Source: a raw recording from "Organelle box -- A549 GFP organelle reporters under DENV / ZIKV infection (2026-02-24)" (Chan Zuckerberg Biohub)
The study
Live A549 human lung adenocarcinoma cells, each well carrying one GFP-tagged organelle marker, were imaged in 3D every 6 h on a spinning-disk confocal under four conditions: two uninfected replicate wells, dengue virus and Zika virus. With this marker there are 9 dengue, 9 Zika and 17 uninfected fields.

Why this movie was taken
It is one of the dengue fields (well C2) in a systematic collection for comparing organelles across conditions; it was not chosen for what it shows. Left panel: GFP-TOMM70, a mitochondrial outer-membrane marker, as a maximum projection that may not span the cells' whole depth, shown at gamma 0.7 with fixed contrast; the brightest parts can saturate. Right panel: label-free phase of the same field, one plane. Scale 0.352 µm per pixel. There are only 4 frames, at 0, 6, 12 and 18 h after the first; filming began a few hours after virus was added, dose not given. No channel reports which cells are infected. Cells can move, divide or detach unseen between frames. Bleaching, drift and focus are uncorrected. Fields of one well may overlap and are not independent replicates.

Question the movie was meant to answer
Do the mitochondria, and the number, shape or arrangement of the cells, change over 18 h in a dengue-exposed well, and if so, how does this compare with Zika-exposed and uninfected wells?

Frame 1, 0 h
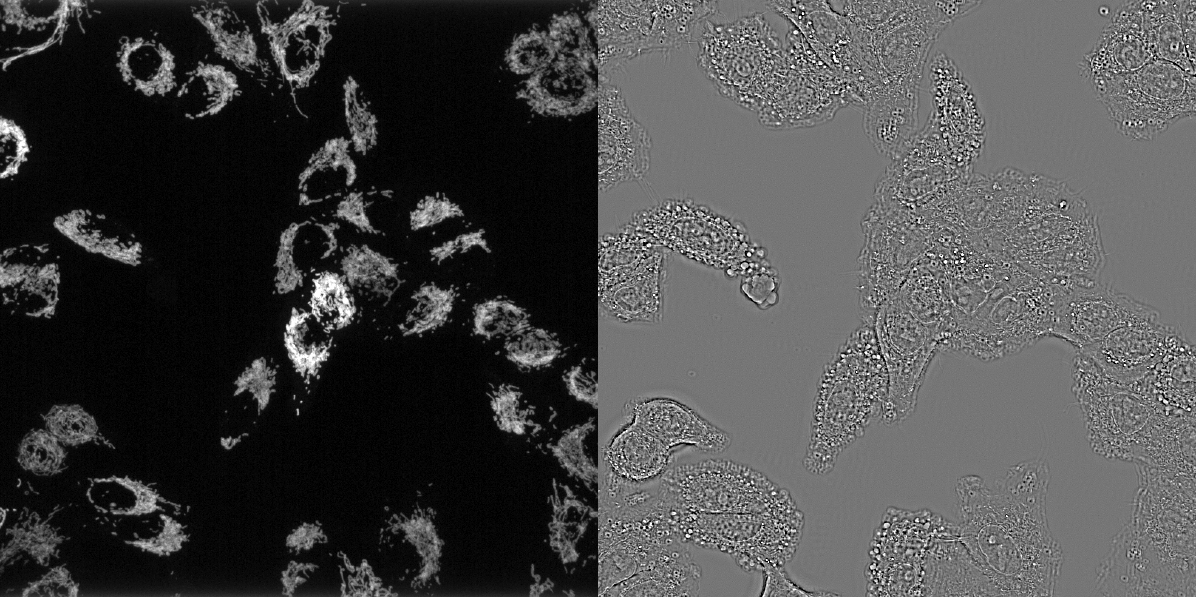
The A549 cells are adherent lung epithelial cells sitting in loose islands with bare substrate between them, so they still have room to spread, migrate and divide. GFP-TOMM70 marks the outer mitochondrial membrane, where TOMM70 receives precursor proteins for import and, in other work, also links MAVS to antiviral signalling (PMC7583919). Mitochondria normally balance fusion by mitofusins against DRP1-driven fission while motors distribute them along microtubules. Dengue replicates on ER membranes that contact mitochondria; published studies report both elongation, through reduced DRP1 activity, and mitofusin cleavage, the latter in A549 cells (PMC4696832), so either direction of change is plausible here.

At this point most cells keep dense networks of short to medium tubules packed around or to one side of the dark nucleus, with a few separate pieces toward the thin, spread margins seen in phase. Neighbouring cells differ severalfold in signal, most obviously the bright central pair, probably through differing tag expression or cell thickness. Many cells are granular, perhaps with lipid droplets or vesicles, and several cells facing bare substrate already have margins studded with bead-like blebs or vesicles: the elongated left-hand cell, which also carries a lobed swelling at its tip, the tapered cell below the central island and a granular pair at the lower left. There is no widespread rounding or detachment. Because virus was added hours earlier and infection is unlabelled, this is an early state, not a pre-infection baseline, and none of these differences identifies an infected cell.

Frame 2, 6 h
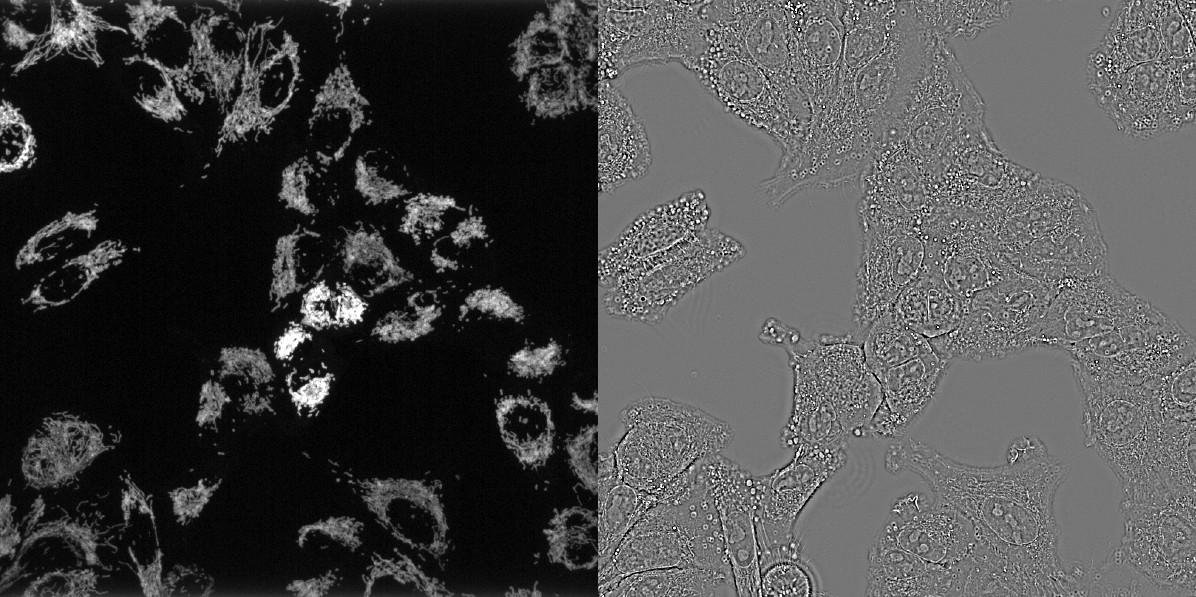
The cells are still behaving as a growing epithelial population: over 6 h they spread, migrate and divide, raising their cover of the substrate from about 58% to 67%. The upper island has pushed a broad, tapering sheet of cells into bare substrate, and cells have closed much of the gap between the central and lower-left islands. Both strongly tagged central cells have probably divided: four compact mitochondrial masses replace two, and in each pair a fresh, straight cell boundary separates two daughters, so each mother shared its mitochondria between them, although mitosis itself fell between frames. One cell at the lower edge is round and refractile, held by retraction fibres, with sparse, short mitochondria; it is more likely in or near mitosis than detaching, though it is cut by the frame.

Mitochondria remain tubular in most cells. Flattening cells, such as those of the upper island and lower left, display looser, longer-looking networks, probably because spreading unpacks them along microtubules, though real elongation is possible. There is no field-wide fragmentation or collapse. Beaded margins persist, most densely around the left-hand pair and along the free edge of the upper island, without general cell loss, so nothing here separates a dengue effect from ordinary growth.

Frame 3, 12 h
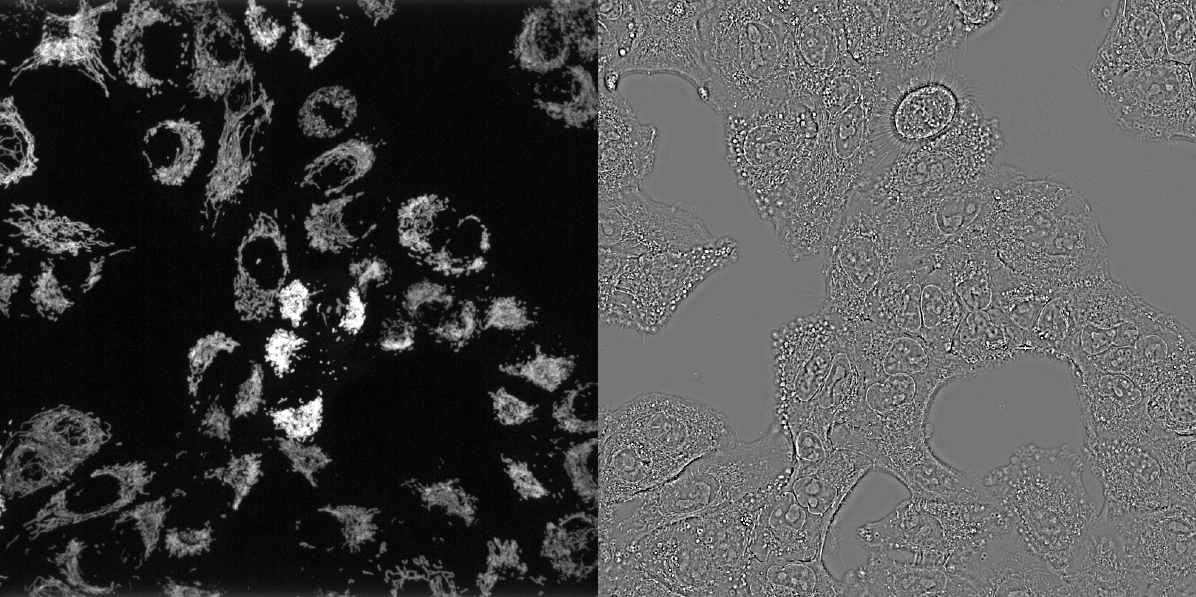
The A549 cells keep multiplying and merging, now covering about 76% of the substrate: islands that were separate join around two enclosed bare gaps with smooth, curved borders, while wide open areas remain to the left and upper right. In the upper island a cell has rounded up, held by radiating retraction fibres, with short mitochondria crowded around a clear central zone where chromosomes and spindle would lie. This strongly suggests mitosis, when DRP1-driven fission is known to break up the network. The refractile lower-edge cell of 6 h is no longer round, and nothing at that edge indicates death, though its fate was not followed.

The four strongly tagged mitochondrial masses have moved apart, each beside its own nucleus, as expected if both bright cells divided. Their mitochondria, and those of several neighbours, look shorter and thicker, with a few ring-like forms. This could reflect high tag expression, recent division, stress or infection, and saturation hides detail in the brightest cells. Upper and left-hand cells keep long filaments, so the shift is local, with no field-wide dengue effect evident.

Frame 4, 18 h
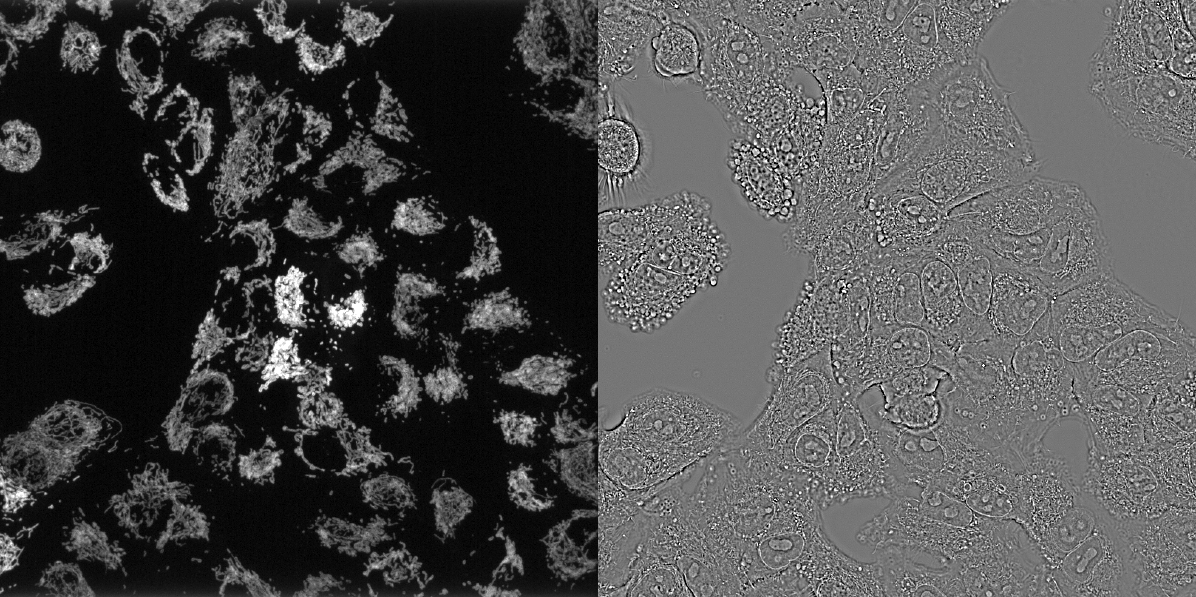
The A549 cells continue to fill the field but have not completed a sheet: they cover about 81% of it, and broad bare areas remain open at the left and upper right. They have nearly filled the larger enclosed gap, from roughly 1,400 to 150 µm², behind thin, ragged lamellae, while the smaller gap shrank much less. The cell that was round in the upper island has been replaced by flat cells, consistent with completed mitosis. A new round cell on retraction fibres at the left edge, with mitochondria spread through it, is probably dividing. A second cell in the upper-left island has rounded with large bulges but keeps tubular mitochondria; mitosis, retraction and early death are all possible.

Some border cells look worse. The left-hand cluster has lost its thin bridge to the cells above and is beaded with blebs or vesicles around most of its free margin; cells at this place were already beaded at 0 and 6 h, and the cluster has not clearly shrunk, so this is a recurring state of edge cells. A neighbouring upper-island cell is compact, with large blebs and short, clumped mitochondria, which suggests local stress, though infection, edge contraction or early death could each explain it.

Only three strongly tagged masses remain distinct. Near the fourth's former place lies a refractile, retracted-looking cell whose mitochondria are only moderately bright, but loss, movement and overlap cannot be separated. Elsewhere tubular networks persist, so there is no field-wide fragmentation, and the blebbing alone cannot be assigned to dengue.

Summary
A549 cells grow by spreading, migrating and dividing, while fusion, fission and microtubule transport keep reshaping their mitochondria. At 0 h the cells formed loose islands, with GFP-TOMM70 marking mainly short to medium tubules packed around the nuclei. By 6 h they had spread into bare substrate, and flattened cells showed looser, longer-looking networks. By 12 h the islands had largely joined around two enclosed gaps, and a round cell on retraction fibres, probably mitotic, carried short mitochondria around a clear centre. By 18 h flat cells occupied its place, the larger gap had nearly filled, and a left-edge cell had rounded in a similar way; its earlier mitochondria had encircled the nucleus. Cell cover rose from about 58% to 81%, leaving wide bare areas on two sides. The two strongly tagged central cells had become four masses by 6 h, each pair split by a new cell boundary, but only three masses remained distinct at 18 h. Blebbed or beaded margins marked some border cells from the first frame to the last, while most of the population kept growing.

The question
This movie answers partly. Cell number and arrangement clearly changed: mitochondrial masses, a rough proxy for cells, rose about 1.5-fold and cover increased at every step, though exact births and losses cannot be tracked across 6 h gaps. Mitochondria changed locally: longer-looking in flattened cells (6 and 12 h), shorter or thicker in strongly tagged cells (12 h), and short and clumped in a blebbing border cell (18 h). I saw no field-wide fragmentation, elongation or collapse; filament alignment fell only slightly by 18 h, to near the uninfected values. Three uninfected fields from two wells grew comparably (about 1.4- to 1.8-fold in masses) and also contain beaded border cells and bright cells with compact, thick mitochondria, so these features are not specific to dengue. In one Zika field, by contrast, several cells had separate, short or ring-like mitochondria at 18 h beside tubular neighbours. These few fields are not a statistical comparison. Infection is unlabelled and there is no pre-infection frame, so neither a dengue effect nor its absence can be established; that needs all the wells and, ideally, a count of infected cells.

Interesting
1. Beaded margins are most obvious on cells facing bare substrate, extensively at 0, 6 and 18 h on the left-hand cells, and similar cells occur in uninfected wells. They could be cortical blebs, attached vesicles or early death; their persistence at one place without obvious cell loss makes rapid death less likely for most. Minute-scale imaging with annexin V, a caspase reporter and later viral-antigen staining would separate these.

2. The strongly tagged central cells have compact, thick-looking mitochondria at 12 h, and their probable daughters stay bright. High tagged-TOMM70 expression might itself promote clumping, a confounder for infection analysis. Equally bright uninfected cells look the same, which supports this, although saturation thickens bright tubules and the cause is unproven. Compare shape with tag level in uninfected cells at lower exposure, with an independent matrix dye.

3. The two enclosed gaps closed unequally between 12 and 18 h: the larger lost about nine-tenths of its area and ended fringed by thin, ragged lamellae, whereas the smaller, still smoothly concave along one side, shrank much less. Crawling therefore probably drove most closure, and a contractile actomyosin cable is less favoured, though two gaps and two time points cannot decide. Image F-actin and myosin, then inhibit myosin or block lamellipodia separately.

